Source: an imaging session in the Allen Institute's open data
# The visual cortex of a mouse that ignored its task: running matters more than a new picture

This mouse had been trained to lick when a picture changed. On this day it answered 7 of 316 changes and spent the hour alternately sitting still and running. Its visual cortex went on registering the pictures, nearly free of rewards and decisions, and it did so in two very different ways.

At rest, the excitatory cells gave a repeated picture only a brief reply, and a minority were suppressed by it and fired when it was left out. During running, the same pictures drew three times as much activity, and a mere repeat drove the cells harder than a changed picture did at rest. Pupil size hardly mattered, but while the resting mouse's pupil was widening, activity rose part of the way towards its running level.

## The circuit and the experiment

Primary visual cortex (V1) receives the eye's signals through the thalamus and passes them to neighbouring areas, including the lateromedial area (LM). Excitatory neurons carry these messages. Local inhibitory neurons, and inputs that convey the animal's state, regulate how strongly they fire.

This Allen Institute session followed 454 excitatory cells in a seven-month-old male mouse, using the calcium indicator GCaMP6f imaged about 11 times a second. Of these, 241 lay in an upper plane of V1, 175 micrometres down in layer 2/3. Another 131 lay in a deep plane of V1 and 82 in LM, both at a nominal 272 micrometres, where the layer is less certain. No cell appeared to be counted in two planes.

One of eight natural pictures flashed for a quarter of a second, followed by half a second of grey. It repeated several times before another took its place, and about one flash in twenty was omitted. The mouse had learned the task with other pictures and had met these in five earlier sessions. Five minutes of plain grey came before and after the task.

"Activity" below means the summed size of the calcium events detected in the cells, a stand-in for firing that misses weak responses. A "repeat" is the fourth or a later showing. Ranges in brackets are 95% intervals within this one session.

## The cells identified pictures that the mouse did not report

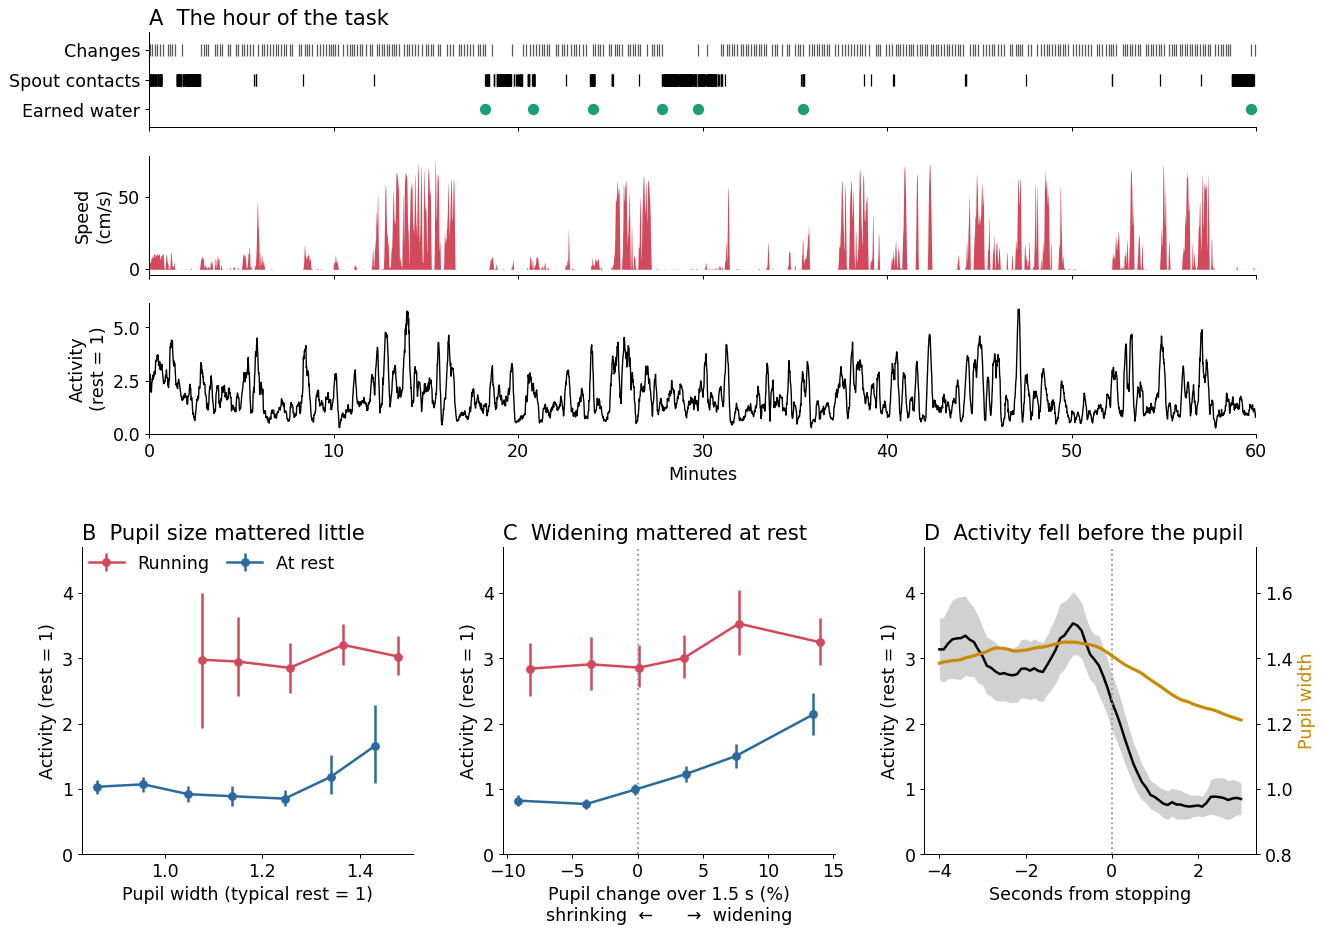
The mouse rested for 52% of the task and ran for 24%, at a median of 28 cm/s (panel A). Much of the remainder held bouts of contact with the water spout. These had no relation to the rhythm of the flashes and came with a displaced gaze, so they may have been grooming. They count as neither rest nor running here. Even the seven answers may have been luck, since the mouse also answered 4 of 43 trials on which nothing changed.

Of the 454 cells, 329 (72%) distinguished among the pictures, and two thirds of those responded strongly to just one. On the 309 missed changes, the population's response to that single flash identified the new picture 94% of the time, where guessing gives 12.5%. A little screen light leaked into the microscope. It confirmed the timing of the flashes, and accuracy on changes was the same with the background signal fully removed.

The changes were not wholly lost on the animal. When it was sitting still, its pupil widened 1.6% (0.6–2.6%) more after a change than after a repeat. The failure to lick therefore probably arose beyond these areas, perhaps from a lack of motivation.

## Running tripled activity, and a widening pupil marked a smaller boost at rest

Repeated pictures drew 3.0 times (2.8–3.3) as much activity during running as at rest. Running significantly raised activity in 231 cells (51%) and lowered it in only 11 (2%). The most affected tenth of the cells supplied 61% of the increase, but the others still doubled their activity. Because event detection favours large responses, the factor of three may overstate the change in firing. In cells that responded during the flash, the fluorescence rise to the preferred picture grew 2.2-fold.

The cells kept their preferences. Activity rose 3.0-fold for a cell's best picture and between 2.1- and 3.7-fold for the other seven, as if everything were multiplied by a similar number. A single repeat could be identified from the population's events 74% of the time at rest and 97% of the time during running.

The effect saturated at a walk. Creeping at 1–5 cm/s already doubled activity, walking at 5–15 cm/s gave a factor of 2.8, and running above 50 cm/s gave 2.9. The running effect held in each quarter of the hour and at each horizontal gaze position. Movement of the brain under the microscope is a poor explanation, since the increase in upper V1 disappeared whenever the picture was omitted.

Pupil size, the usual sign of arousal, predicted little (panel B). Resting cells were on average as active with a wide pupil as with a small one (ratio 1.0, 0.85–1.18). With the pupil similarly wide in both states, running still multiplied activity by 2.8. But nine in ten wide pupils at rest came within ten seconds after a run, and most were already shrinking.

Whether the pupil was widening mattered much more (panel C). At rest, the fifth of repeats on which it widened most drew 1.9 times (1.65–2.1) the activity of the fifth on which it shrank most. This held in all three planes, in fluorescence, away from any run and when the wheel was at its stillest. Running still multiplied activity, by 2.9 when the pupil was steady and 1.5 when it was widening fastest.

The cortex changed state faster than the pupil (panel D). Between one and two seconds after the ends of some 40 running bouts, activity had fallen from 2.8 times its resting level to 0.7 times. The pupil was still 27% wider than its resting size, but it is a sluggish gauge, so this does not rule out arousal.

Running is well known to strengthen visual responses. A large survey found that pupil size and running speed gave almost the same results, as expected if both reflect general arousal (Christensen and Pillow, 2022). Axons that release noradrenaline and acetylcholine in cortex become active up to a second before the pupil widens, and the acetylcholine axons stay active throughout walking (Reimer et al., 2016). Such inputs could explain both the brief boosts at rest and the lasting one during running, although small unmeasured movements might also contribute. A popular account has VIP interneurons freeing excitatory cells from inhibition. It is incomplete, because the other main inhibitory classes also become more active when a mouse runs during visual stimulation (Pakan et al., 2016). None of these inputs was recorded here.

## Running lengthened the response, and LM felt it even without pictures

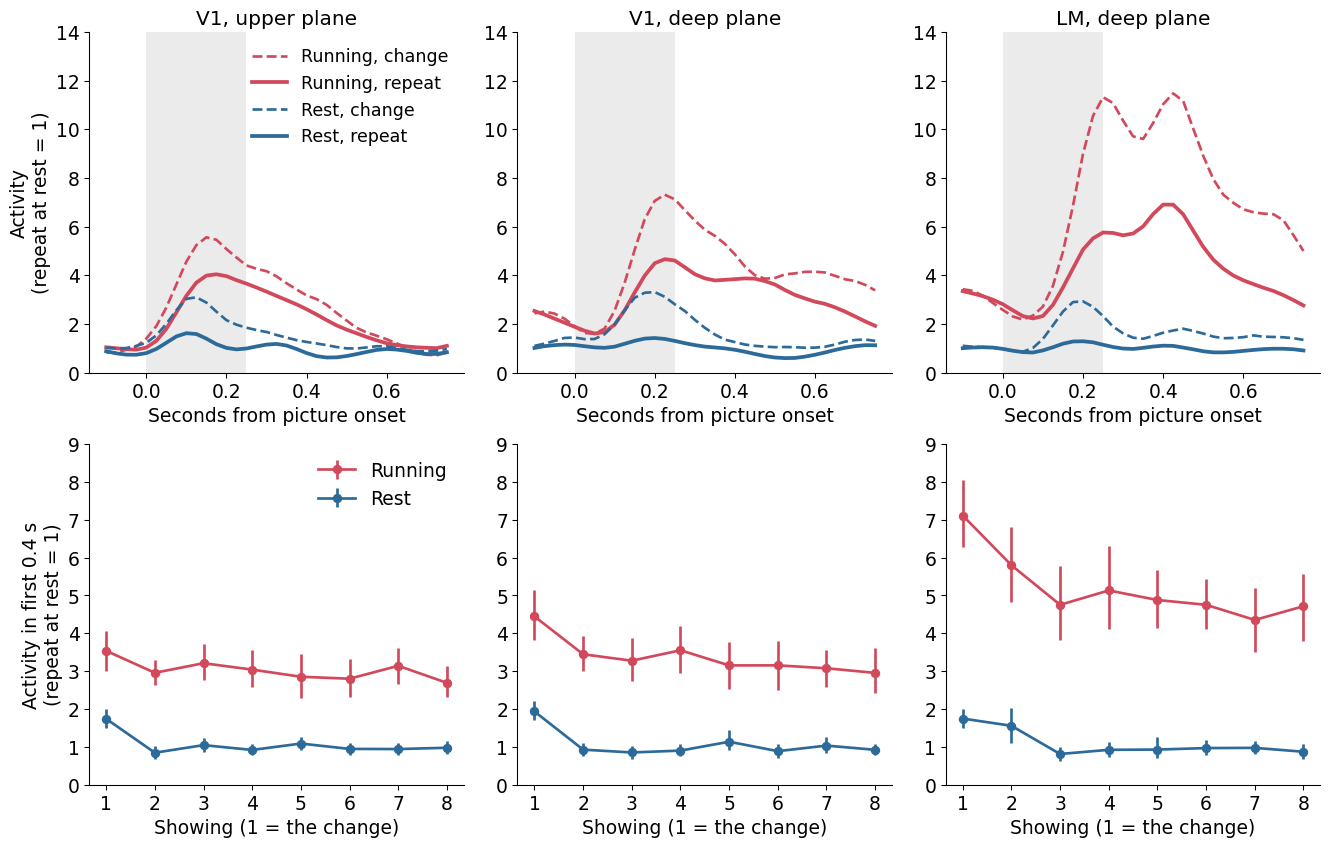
At rest, upper V1 answered a repeat with a small pulse that peaked near 0.1 s and had subsided while the picture was still on (top row; grey marks the flash). Running enlarged activity in the first 0.14 s by a factor of 1.8, but activity over the next 0.16 s by a factor of 3.6.

Fluorescence shows this directly. At rest, upper V1 cells driven by the flash brightened by 9% in the first 0.1 s of their preferred picture and then rose no further. During running they brightened by 14% in the same interval and went on to 23% by the end of the flash. Electrical recordings have shown a similar shift from transient to sustained firing in V1 (Horrocks et al., 2024). A plausible mechanism is that inhibition, or a pause in thalamic input, cuts the resting response short, and that running weakens this brake.

The three planes differed. Running multiplied total activity during repeats by 2.4 in upper V1, 3.3 in deep V1 and 4.5 in LM. This need not mean that visual amplification grows from stage to stage. The fluorescence rise to a preferred picture grew about equally in all three, by factors of 2.4, 2.1 and 2.1.

The clearer difference appeared with no picture on the screen. In the two long grey periods, running multiplied activity by only 1.1–1.2 in upper V1, but by about 1.8 in deep V1 and 2.6–3.1 in LM. Upper V1 thus needed a picture to show much net effect of running, while some deeper cells were excited without one. Five cells in each deep plane supplied over half of its increase. They may receive more direct movement-related input. With only one plane in LM, this is a guess about these particular patches of cortex.

## One showing was enough to adapt V1

In the first 0.4 s, a changed picture drew 1.8 times (1.6–2.0) the activity of a repeat at rest, and 1.4 times (1.3–1.6) during running (bottom row of the figure above). Fluorescence responses to preferred pictures gave nearly the same ratios. Running did not shrink the extra activity that a change added. It enlarged the repeat response on which that extra was laid.

In resting V1 the decline was complete in one step. The second showing drew only 0.8–0.9 times the activity of later repeats, and the following showings brought no further loss. LM took one more flash, with a second response still 1.6 times (1.1–2.1) its final level, although a lingering response to the change could contribute to that. During running, activity slid by a further fifth over long series of repeats.

The old picture mattered mainly by being the same or different. A cell's response to its preferred picture was not detectably smaller when the preceding picture had also driven it (+8%, range −20% to +38%). The identity of the old picture could be recovered from the response to the new one only 20% of the time, against 15% by chance. Even this small trace vanished when the first 0.2 s was left out, so it may be leftover calcium.

These results suit adaptation of the particular inputs a picture uses better than fatigue of the whole cell, though modest fatigue is not excluded. Depressing synapses have been proposed as the memory that solves this task (Hu et al., 2021). Here adaptation operated with almost no task performance.

It was, however, a smaller influence than running. A repeat during running drew 1.7 times (1.5–1.9) the activity of a change at rest, or 1.3 times in fluorescence. A downstream area could not detect changes by applying one fixed threshold to these cells' total output. It would need to allow for movement, or notice which cells were firing.

## A third of the reliable cells fired after the picture had gone

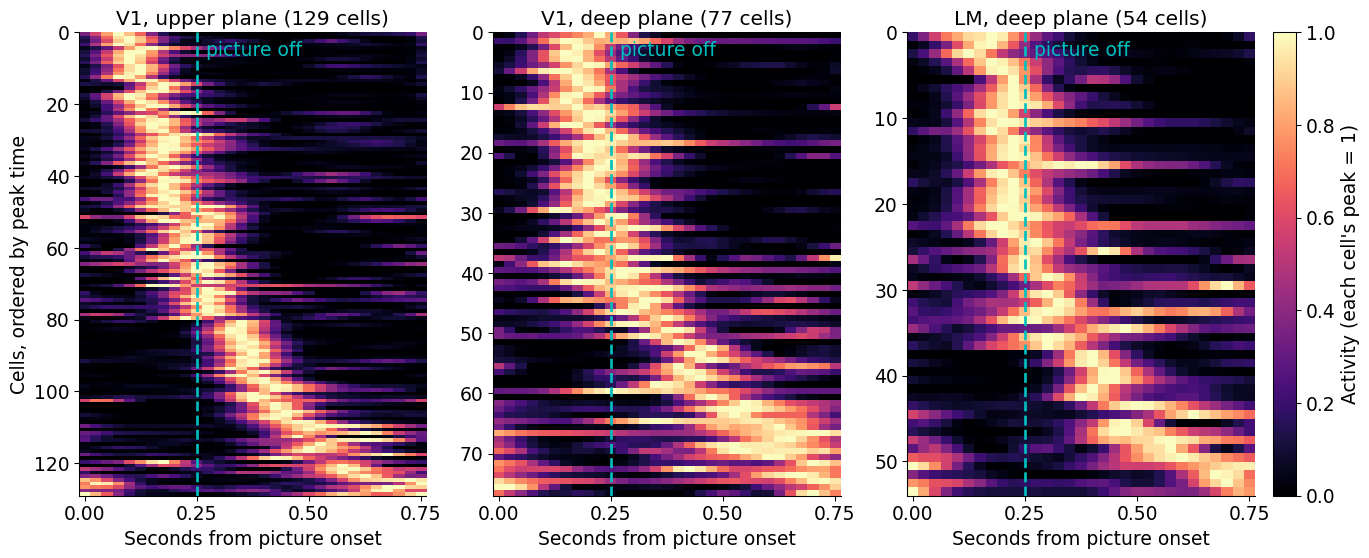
Of the picture-selective cells, 260 had a reproducible time course. Each row above shows one cell's response to its preferred picture, ordered by its peak in one half of the trials and displayed for the other half. The cells kept their places, with a rank correlation of 0.89 between halves, or 0.68 across all selective cells.

Some 153 cells responded during the flash. Another 94 (36%) had both their steepest rise in fluorescence and their peak activity after it ended, so they were not simply showing the slow decay of calcium. This late group made up 36% of the reliable cells in upper V1, 38% in deep V1 and 33% in LM. Most peaked between 0.35 and 0.7 s after picture onset, and 36 peaked at least a quarter of a second into the grey.

Late cells needed the picture to have appeared. When their preferred picture was due but omitted, their activity fell to 22% of its usual level. Running boosted them as much as it did the early cells, about threefold. They were less sensitive to repetition, however. A change gave them 1.3 times their repeat response, against 1.7 times in early cells.

The grey gap therefore held its own representation of the picture. Activity from 0.15 to 0.45 s after the picture vanished identified it 43% of the time at rest and 75% during running. This was largely a new pattern. Early and late patterns were each reproducible (correlations of 0.85 and 0.72) but resembled each other only weakly (0.15).

The probable origin is a response to the picture's disappearance, which is itself a patterned change in light, together with rebound from inhibition. Whether the mouse could use it as a memory is unknown. The order of firing also says little about the route through cortex. Early cells peaked about 50 ms sooner in upper V1 than in the deep planes, but their fluorescence rose fastest at the same median time in all three, about 0.125 s.

## A missing picture released a minority of suppressed cells

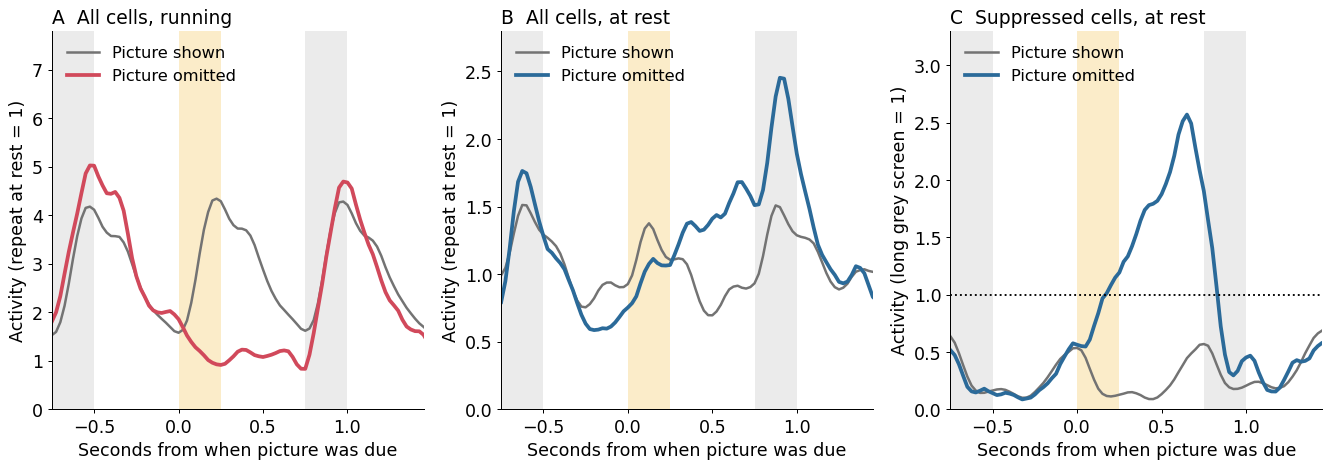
During running, omitting a picture (yellow band) did the expected thing: activity fell to 0.37 times (0.31–0.46) that of a repeat (panel A). At rest the sign reversed, and activity over the whole 0.75 s cycle rose to 1.3 times (1.1–1.55) that of a repeat (panel B). The excess came after the flash would have ended. The reversal appeared in both V1 planes and was not reliable in LM.

A minority of 37 cells (8%) accounted for it. They were significantly more active after an omission than after a repeat, and they made up 7–8% of every plane. Without such cells, the resting population's activity during omissions was 0.86 times (0.72–1.02) that of a repeat.

These cells were suppressed by the pictures. Panel C shows such cells on trials that played no part in choosing them. The stream of flashes held them, on average, at a quarter of their activity on a long grey screen, measured mostly after the task. Each flash pushed them down to about a tenth, and they recovered to about half before the next arrived. When it failed to arrive they kept climbing, reaching 2.6 times their grey-screen level 0.65 s after the picture was due. The next flash shut them down within about 0.2 s. This ramp is an average, for a typical cell gave a detectable event on only about one omission in fifteen.

They also climbed during running, to about three times their activity after a repeat, compared with sevenfold at rest, and reached only about half their resting omission response. The reversal of the whole population is thus a matter of balance. In the running mouse, the lost visual response far outweighs the weaker release of the suppressed cells. In the resting mouse, the visual response is so small that the release wins.

That balance depends on how the signal is measured. Average fluorescence, which lags firing, overtook that of a repeat only late in the gap and was no higher over the whole cycle. The late excess largely disappears when all surrounding background fluorescence is subtracted, a harsh step that also removes much of the average visual response. The individual cells are a firmer result, since 30 of the 37 remain significant.

It is tempting to call their activity a prediction error, but something simpler would do. The climb began in every ordinary gap, before the cells could know that a flash would be missing. Only 4 of the 37 clearly depended on which picture was omitted, although their events were too rare for a strong test. Release from picture-driven inhibition, followed by a rebound, could explain the ramp. So could an expectation of the next flash, and a fixed rhythm cannot separate the two.

Electrical recordings in this task likewise found firing that ramps through an omission without interruption (Nitzan and Buzsáki, 2025). In imaging, such ramps were prominent in VIP interneurons with familiar pictures, but not in the average excitatory population (Garrett et al., 2020). This session shows that an excitatory minority can ramp strongly, and that running hides it in the average.

## What this session adds

In this one disengaged mouse, each flash set off three partly overlapping kinds of response among excitatory cells. Early cells reported the picture and adapted after a single showing. Late cells reported it again after it had gone. Suppressed cells grew more active through the first second or so of blank screen. Running amplified the first two groups two- to threefold, and even at rest the population was nearly twice as active while the pupil widened as while it shrank. Whether the same balance holds in a mouse that is working for its water cannot be learned from seven successful trials.

